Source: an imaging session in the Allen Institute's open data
# Deep visual cortex falls quiet when the mouse starts to drink

Sixty times in one hour, a mouse received a drop of water. Each time, the screen in front of it went on flashing the same photograph and its eye stayed open. Yet for about a second and a half, excitatory neurons deep in its primary visual cortex lost nearly three quarters of their response to that picture. Then the response returned, while the mouse was still standing and still licking.

The pause interrupted a circuit that was otherwise busy throughout the stimulus cycle. One set of cells answered the pictures, and a smaller set fired in the grey gaps between them. Both sets told the pictures apart, and both fell quiet during drinking, although the second also quietened when the mouse merely stopped running. The circuit signalled a change of picture just as well when the mouse ignored the spout as when it licked eagerly.

## The circuit and the task

Primary visual cortex receives the eye's signals through the thalamus. Its deep excitatory neurons combine that input with activity from the upper layers and send the result to other cortical areas and to subcortical structures that guide movement. Here, 83 excitatory cells were imaged 375 micrometres below the surface, probably in upper layer 5, in a four-month-old female mouse. The cells carried the calcium indicator GCaMP6f, which brightens when a neuron fires. Brief rises in brightness, called calcium events, stand in for firing, although isolated spikes are often missed.

The mouse ran on a disc with its head fixed. One of eight photographs appeared for a quarter of a second, followed by half a second of grey, over and over. Occasionally the picture changed, and a lick between 0.15 and 0.75 seconds later earned water. The mouse earned 55 drops and was given five free. Licking too early postponed the change. On 174 occasions a picture was left out. Five minutes of grey screen came before and after the task, and a short film ended the session.

The pictures were familiar from 19 earlier sessions, but the mouse had met omissions in only one. It ran for 86% of the task. It also started slowly, catching 8 of 97 changes in the first twenty minutes and 31 of 45 in the last twenty. All measurements below come from this one session unless credited to other work.

## Two populations take turns

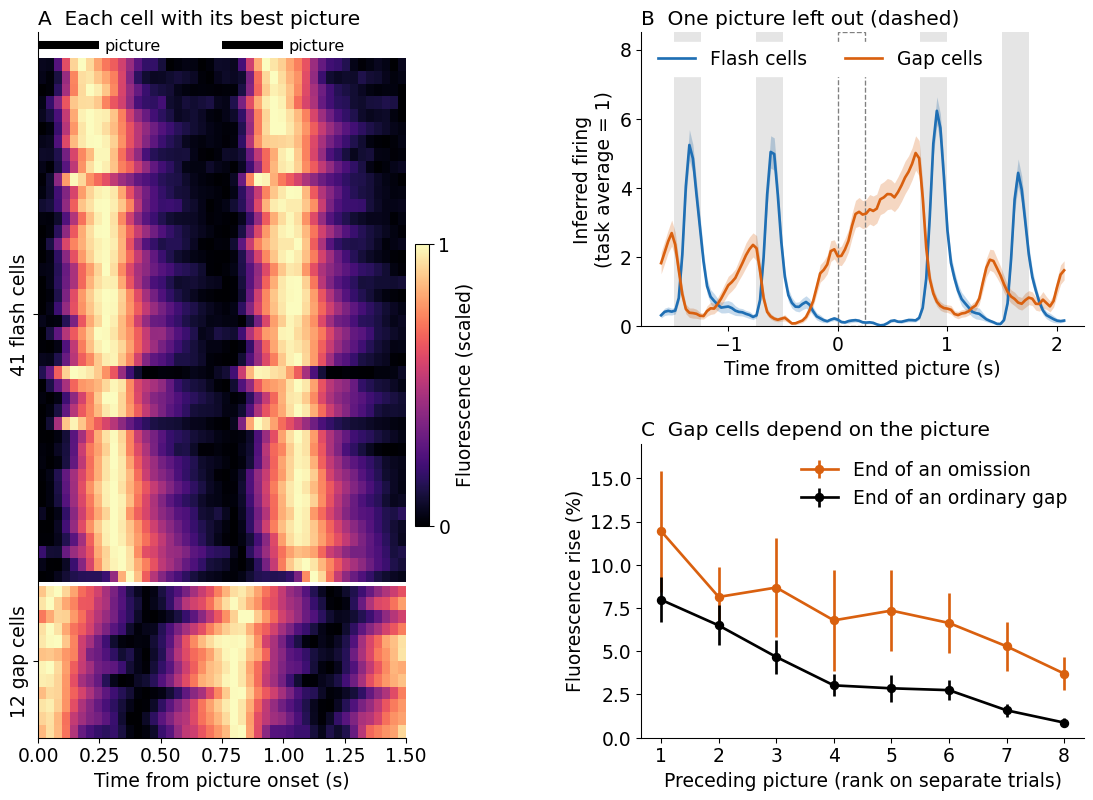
Forty-one cells, about half, brightened by at least 2% in response to their best picture, and some fifteen more by at least 1%. The 41 "flash cells" began firing within about 0.1 seconds of picture onset and peaked near 0.16 seconds (panels A and B). They were narrowly tuned. In 27 of them, only one picture drew more than half the maximum response, and the typical cell gave its second choice 36% of the response to its first. Together they identified the picture on 96% of held-out flashes, where guessing would give 12.5%. Coverage was uneven: two of the pictures were the favourites of 20 cells, while another was the favourite of just one.

Twelve cells, 14% of the total, kept the opposite schedule. These "gap cells" began firing about 0.2 seconds after a picture vanished, climbed through the grey interval, and shut off within 0.1 seconds of the next picture. Their firing late in the gap was roughly ten times their firing during the picture response. Though few, they supplied 31% of all inferred firing in the task. They were scattered across the field, no more clustered than a random set of cells.

The likeliest mechanism is that each picture excites a few well-matched cells and recruits inhibition that reaches many more. Gap cells would be neurons with enough background drive to fire whenever that inhibition fades. Inhibitory cells were not recorded, so this is an inference. Electrical recordings in the same task have found such stimulus-suppressed neurons to be more common in deeper layers (Nitzan and Buzsáki, Science Advances, 2025).

## Gap cells carry a trace of the last picture

When a picture was omitted, flash cells stayed quiet, at 7% of their usual firing. Gap cells kept climbing until the next real picture arrived. On average they fired 1.8 times as much as they did late in an ordinary gap, and 8 of the 12 rose significantly further. The climb had begun before the picture was due, so it needs no explanation in terms of surprise. It was also more than a return to rest: firing during omissions was two to four times that on the long grey screens.

Less expectedly, all 12 gap cells depended on which picture was being repeated. At the end of an ordinary gap, they stood on average 8% above baseline after their best picture and under 1% after their worst, with the ranking taken from separate trials (panel C). The screen was the same grey in both cases. These twelve cells alone identified the preceding picture 41% of the time. During omissions, about a second after the last picture had vanished, they still reached about 30%, where luck could give up to 18%.

That late information may be only lingering calcium, since the fading signals of flash cells did nearly as well. Judged by inferred firing alone, gap cells reached 22% in ordinary gaps, well beyond luck over so many trials, but only 15 to 21% in the far fewer omissions. The picture dependence is therefore firm in ordinary gaps and unproven across omissions.

Ramps between familiar pictures are well known in VIP inhibitory neurons of the upper layers, where they were rare among excitatory cells (Garrett and colleagues, eLife, 2020). Nitzan and Buzsáki described ramps that run straight through omissions, but could not read out the omitted picture. A reasonable guess for the selective ramps here is rebound: each picture leaves its own pattern of adaptation and inhibition, which determines who fires when it goes away. Nothing here shows that the mouse uses this trace as a memory.

## Both populations fall quiet as drinking begins

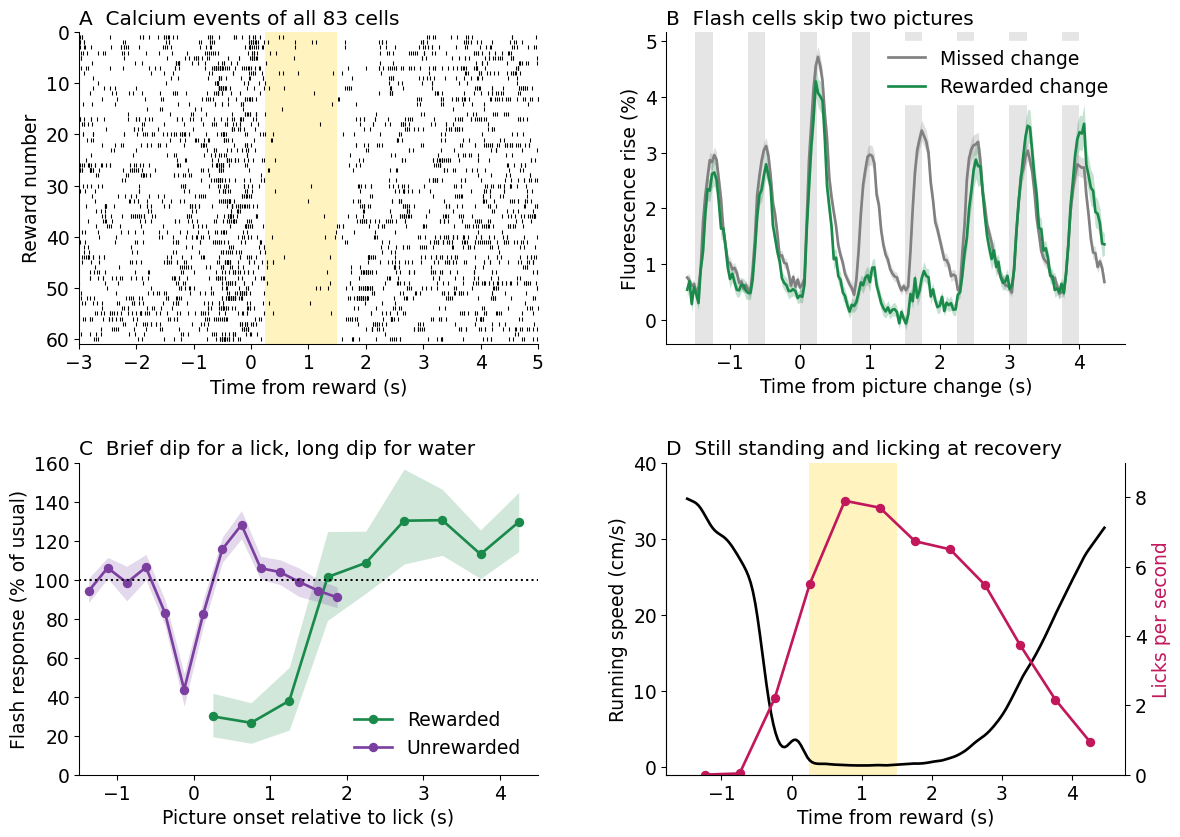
Across the task, the 83 cells together produced 6.1 calcium events per second. Between 0.25 and 1.5 seconds after a reward they produced 0.7, a fall of 88% in a count that misses weak firing (panel A, yellow band). After 29 of the 60 rewards there was no event at all, something that happened in 3% of randomly chosen windows. None of a thousand time-shifted versions of the reward sequence came close, and virtually every cell fell below its own task average.

Pictures arriving in the first 1.25 seconds after reward drew only 28% of the usual fluorescence response from flash cells (95% interval, 21 to 34%). The reduction exceeded half in 35 of the 41 cells. In effect, the population skipped two pictures, which it did not do after missed changes (panel B). Gap cells dropped to 3% of their usual firing.

The obvious explanation is that the mouse stopped running, since running is known to strengthen visual responses. Indeed, during the film these cells were about three times as active when the mouse ran as when it rested. But brief stops without licking left flash responses at about 90% of normal. And from about 1.75 seconds after reward, flash responses were back at full strength while the mouse still stood and licked six times a second (panels C and D). They even overshot, to 128%, though the overshoot accompanied gaze shifts and largely disappeared when the eye held still.

For gap cells, stopping may be much of the explanation. During the task, stops without licking cut their firing to about a third. They also recovered more slowly from a reward. Between 1.75 and 3 seconds they were still at half their usual firing, and they regained it only as the mouse set off again. The background drive that fills the gaps therefore seems to depend on locomotion more than the picture response does.

The eye does not explain the silence. There were no blinks, gaze hardly moved, and the pupil averaged its earlier size. Brain movement is a more serious rival. The tissue shifted about 5 micrometres sideways as drinking began, and evidently changed focus too. The brightest cells gained up to half or lost up to a third of their contrast, and settled back just as the responses returned.

However, flash cells that came into better view were also suppressed, to 36% of their usual response, against 22% for those that dimmed. Sideways shifts of about 3.5 micrometres without licking left 77% of the response, whereas smaller shifts during drinking left 30%. The surrounding mesh of axons and dendrites, the neuropil, should be little affected by a small change of focus. It too lost 69% of its picture response, while its overall brightness changed by less than 1%. Movement may deepen the apparent pause, but is unlikely to create it.

Water was not needed to start the suppression. Around 510 unrewarded lick bouts, typically of two licks, flash responses dipped to 44% for pictures arriving just before the tongue touched the spout. They recovered within half a second. Even on the long grey screens, 34 lick bouts cut gap-cell firing by 82%. Stops without licking did much less there, so licking seems to add a suppression of its own.

Suppression around reward is known from electrical recordings in this task, where it accounted for 86% of reward-modulated neurons in primary visual cortex (Souza and colleagues, Frontiers in Behavioral Neuroscience, 2026). This session shows how deep it can go, and that in flash cells it is tied to the beginning of the act. One guess is that a signal accompanying the reach for the spout inhibits cortex or its thalamic input, and persists until the drop is consumed. Because the neuropil also quietens and both populations fall together, a broad loss of drive is more plausible than competition between the two.

## The cells report changes that the mouse lets pass

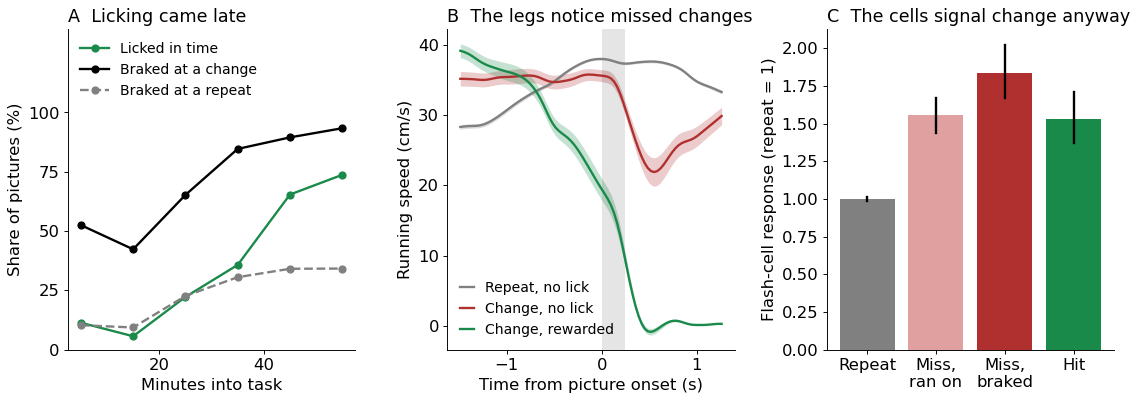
A new picture drew 1.63 times the flash-cell response that the same picture drew after many repeats. Most of that advantage was gone by the second showing, at 1.19 times. Twenty flash cells responded significantly more to a change, and three responded less. A picture following an omission drew 1.29 times the usual response. Partial recovery after a longer rest fits adaptation, which other work proposes as the short-term memory behind this task (Hu and colleagues, PLoS Computational Biology, 2021).

The change signal did not follow performance. It was 1.53 times the repeat response on the 55 hits and 1.67 times on the 142 misses, with no reliable difference once picture and time in the session were allowed for (panel C). While the hit rate rose from 8% to 69%, the signal did not grow, standing at 1.71 early and 1.52 late. Unrewarded licking quadrupled over the same period, so much of the improvement was a greater readiness to lick.

The mouse's behaviour shows that many misses were noticed. On 37 misses it licked too late, about twice as many as its habitual licking would produce. On 98 others it was running and did not lick at all, yet in 35 of these it braked to less than half its speed. It did so after only 5% of comparable repeats, and after none of 21 sham changes. Slowing began roughly 0.15 seconds after the new picture appeared (panel B). Counting all trials, braking distinguished changes from repeats from the first minutes, long before licking became common (panel A).

Flash cells responded more on the misses with braking than on those without, 1.84 against 1.55 times the repeat response (p = 0.007, allowing for picture and time). A stronger visual response might trigger the brake. The difference was already emerging in the first 0.19 seconds, clearly in the neuropil and marginally in the cells, but slowing began so early that cause and effect cannot be separated. The safer conclusion is that the change signal was available all hour, and that other circuits probably decided whether it led to a lick.

## Little in these cells foretells an impulsive lick

Once engaged, the mouse fell into a rhythm of running, braking and trying the spout, with a median of 4.2 seconds between unrewarded bouts. On average its speed began to fall more than a second before a lick, from 35 to about 3 centimetres per second. Some successes probably came from this rhythm: on 21 of 55 hits the mouse had already halved its speed before the picture changed, compared with 9 of 142 misses.

If impulsive licks were false sightings of a change, flash cells should respond strongly just beforehand. They did not. Their response to the preceding picture was at most 8% larger than usual, far short of the 63% added by a real change. On a scale where 0.5 is chance and 1 is perfect, it predicted a lick at 0.53. The neuropil reached 0.56, and the mouse's own deceleration reached 0.74. Gap cells were 15% less active before licks, but running accounted for most of that. These licks probably arose from timing or urge generated elsewhere, although this small patch sees only part of the screen.

## Cells that share a picture share little else

Flash cells that preferred the same picture rose and fell together as pictures changed, but their flash-to-flash fluctuations were nearly independent. With running, pupil, gaze and drift accounted for, the average correlation was 0.02 across 124 such pairs, just outside the chance range of about ±0.01. Pairs with different favourites averaged 0.002. Measurement noise dilutes these values. Among the 13 strongest cells, pairs with a common favourite averaged 0.05 over all flashes and 0.13 while that favourite was showing, against about zero for the other pairs.

This weak grouping fits the known tendency of similarly tuned excitatory neurons to connect to one another (the MICrONS wiring study, Nature, 2025), though common input would do the same. A hint of it survived on the grey screen in fluorescence, but not in inferred firing. Gap cells were equally loose, correlating at 0.02. Their shared schedule seems to be imposed by the stimulus, with little sign that they ignite as a group.

## Preferences hold, but a film recruits other cells

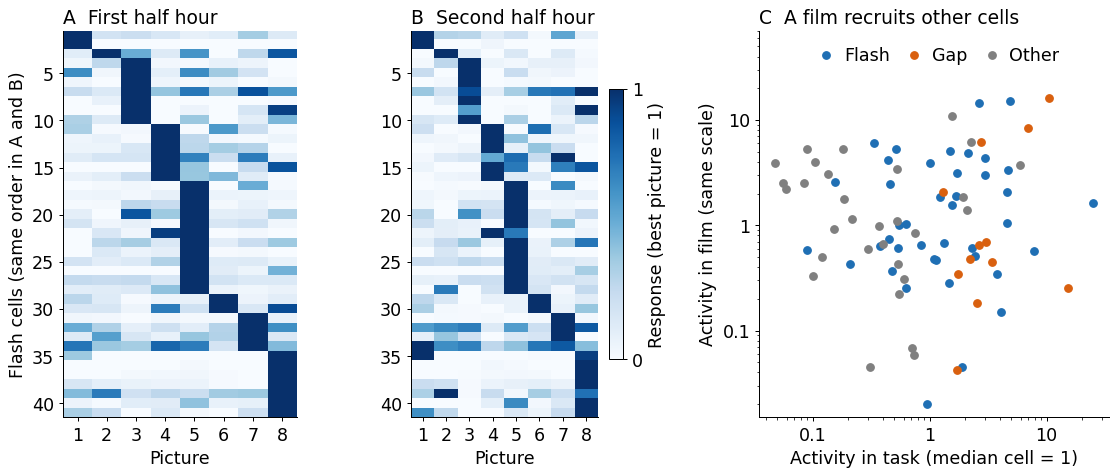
Between the reluctant first half hour and the eager second, 34 of 41 flash cells kept the same favourite picture (panels A and B). Interleaved sets of trials, which reveal how much noise alone can do, agreed for 38. The median correlation between early and late tuning was 0.95. Gap cells were less steady, with a median correlation of about 0.7. Only 5 of the 12 kept their favourite, against 8 for interleaved trials.

Response size moved more than preference did. The median flash cell lost 16%, while three more than doubled. These shifts varied with position in the field, which itself slid about 18 micrometres during the task, so they may be optical and should not be read as learning.

The 30 cells belonging to neither population were far from dead. Twenty-five followed the film reliably across its ten repeats, as did 63 of all 83 cells. About a dozen of the 30 did so strongly enough to show in inferred firing, and the group's share of all firing rose from 12% in the task to 33% in the film.

A cell's activity in the task said almost nothing about its activity in the film (rank correlation 0.02, panel C), whereas activity early in the task predicted activity in its last five minutes well (0.69). The mouse ran for only a third of the film, but the mismatch was the same while it ran. Cells had to be active at some point to be found, which may exaggerate this contrast. Most probably, eight photographs simply miss the features that many of these narrowly tuned neurons prefer.

In this mouse, then, the picture determined which deep cells fired, both during the flash and after it, and the flash cells' preferences outlasted a large change in motivation. How much the cells fired also depended on the animal's own actions. Firing in the gaps flagged when it stopped running, and both populations were quietest in the first moments of drinking.

